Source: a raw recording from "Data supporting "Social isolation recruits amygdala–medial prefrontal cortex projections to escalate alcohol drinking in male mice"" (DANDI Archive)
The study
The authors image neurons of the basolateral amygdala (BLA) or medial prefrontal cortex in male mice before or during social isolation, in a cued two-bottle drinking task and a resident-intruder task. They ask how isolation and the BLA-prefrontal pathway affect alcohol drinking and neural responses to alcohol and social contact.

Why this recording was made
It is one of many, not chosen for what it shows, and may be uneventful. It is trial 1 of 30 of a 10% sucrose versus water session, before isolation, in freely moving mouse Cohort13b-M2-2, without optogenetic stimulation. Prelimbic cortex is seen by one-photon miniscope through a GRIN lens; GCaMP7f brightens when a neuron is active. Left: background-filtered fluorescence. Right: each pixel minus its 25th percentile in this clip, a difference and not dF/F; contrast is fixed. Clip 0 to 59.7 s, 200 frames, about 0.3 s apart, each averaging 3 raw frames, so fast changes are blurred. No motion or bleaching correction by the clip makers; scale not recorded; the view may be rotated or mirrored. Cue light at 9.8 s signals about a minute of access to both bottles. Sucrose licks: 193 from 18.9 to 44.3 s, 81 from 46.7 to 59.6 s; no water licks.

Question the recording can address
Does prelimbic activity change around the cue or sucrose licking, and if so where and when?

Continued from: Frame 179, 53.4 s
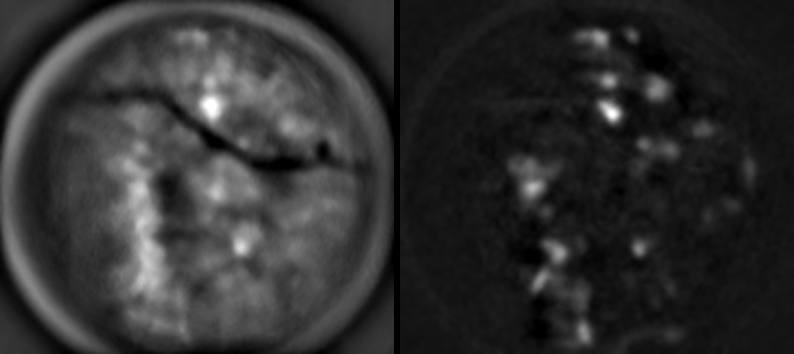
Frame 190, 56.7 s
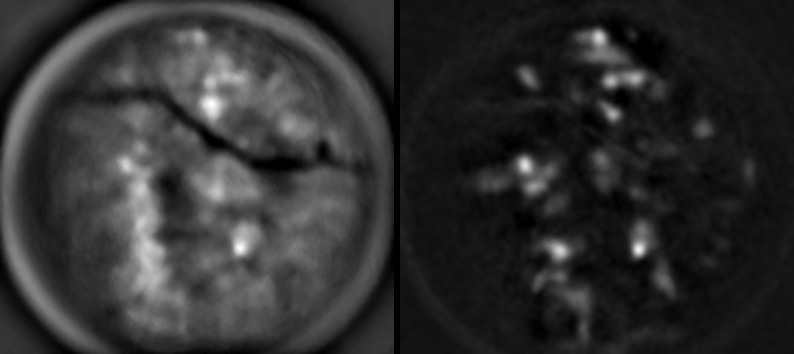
The second bout's leading cell across the vessel loses its lead as licking continues, and prelimbic activity spreads among other neurons. It dims from 54.0 s, as expected if firing tapers while calcium clears. A cell farther toward the field edge, at the site that accompanied the first-bout cell at 22–28 s, brightens by 54.0–54.6 s, and an adjoining source appears at 56.1 s and matches it by 56.7 s. Near the opposite flank of the field, a cell that had joined at 36 s bursts again, peaking near 54.3 s.

The new source beside the ridge peaks near 54.0 s, confirming the burst I suspected, then fades over seconds. Its neighbour, the broad source from the bout's start, re-brightens by 55.2 s and overtakes it by 56.1 s, so these are probably two cells bursting in sequence. The compact near-side source, which had been weakening, re-brightens from 54.6 s and stays strong, while an isolated cell across the vessel appears at 54.6 s and persists.

These trends outlast the flickering vessel-edge traces, favouring firing over movement; the faint patch beside the vessel is less certain. Ongoing licking thus accompanies both loss and gain of activity.

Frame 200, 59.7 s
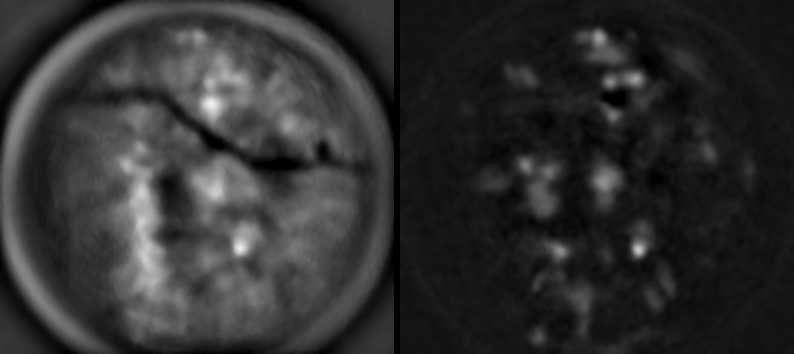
In the last three seconds, as the second sucrose bout continues almost to the clip's end, prelimbic activity passes to two near-side sites. Beside the ridge, a patch adjoining the earlier pair strengthens by 57.3 s and then wanes as the pair's brighter cell also fades, fitting staggered bursts in neighbouring cells. The faint patch by the vessel, uncertain before, brightens from 59.1 to 59.7 s, after the tissue shift at 58.2 s has cleared, so firing by one or more cells is now the better reading.

Across the vessel, the first bout's dominant cell drops below its low baseline and stays there, consistent with reduced firing, though a small shift could contribute. The second bout's leading cell beside it is still weakly bright, again setting the two apart. The source that joined toward the field edge peaks near 57.3–57.6 s, then dims. The compact near-side source remains bright, so its firing probably continues.

Overall, the trial shows local, staggered recruitment around cue and licking, with more neurons active late in the second bout, but comparable turnover before the cue leaves any causal link unresolved.

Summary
Prelimbic pyramidal neurons, restrained by interneurons, combine inputs about cues, reward and internal state. Spiking loads calcium, which GCaMP7f reports. In this trial only a small set of neurons was strongly active at a time, most for one to several seconds, and activity passed between them. Turnover was already under way before the cue (0–9.8 s). After it, a near-side cell was active from 12.0 to about 16 s, and another near-side cell peaked around 17.7 s, before any sucrose. Soon after licking began at 18.9 s, a vessel-side cell (from about 20 s) and several others brightened. The dominant cell across the vessel then stayed bright from 23 to 30 s before fading as its neighbours took over. Activity dwindled late in that bout. A compact near-side source bridged the lick pause (43.2–48.0 s). In the second bout an adjoining neuron, not the first-bout cell, led from 49.2 to 54 s, then yielded to near-side and ridge cells. Slight tissue movement recurred throughout.

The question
The movie answers this partly. Individual neurons change around the cue and licking, but the number clearly active does not step up at the cue or first lick: it stays at roughly 7–10. It falls to about four at 42–45 s, before and into the lick pause, and grows to about 13 at 51–60 s in the second bout. After the cue, cells beside the vessel and deeper on the near side brighten (10.5–15.6 s; see 12.9 s). Within about 1–3 s of the first lick, the vessel-side cell and others rise (20.4–21.9 s), followed by the dominant cell (21.9–25.8 s; see 25.8 s). No strong cell clearly repeats its timing in both bouts; the cell that rises at 49.2–50.7 s is the first one's neighbour. In rats, licking bouts modulate many mPFC neurons, most of those found in rostral prelimbic cortex [PMC3622888], so lick-related changes are plausible. However, comparable turnover precedes the cue, and a trial from another mouse with only three licks shows similar turnover and a large late rise. Two bouts in one trial cannot establish a link.

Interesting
1. Two adjoining neurons lead the two bouts, each starting about 2.5–3 s after licking begins. They might share input yet be recruited differently from bout to bout, or the match may be chance within ongoing turnover. Confidence is high that they are separate sources, low in the meaning, because the first also fired before the cue. Test: motion-correct, separate the two, align each to bout onsets over all 30 trials and compare with lick-time shuffles.

2. The compact near-side source stays bright across the lick pause, weakens, and is bright again from 54.6 s to the end. It could hold a motivational or positional signal independent of each lick. Confidence is moderate in the persistence, low in the function. Test: track it through pauses with video of posture and location.

3. Adjoining sources often become active at different times, as beside the vessel (28–31 s), beside the ridge (53–57 s) and in the rounded near-side structure, whose parts lead at 12–16 s, 20–24 s and from 43 s. Neighbours might share input or local excitation, but spillover, mixed depths or movement could mimic this. Confidence is low. Test: motion-correct, separate the sources, compare correlation with distance against shuffled data, then repeat with two-photon imaging.

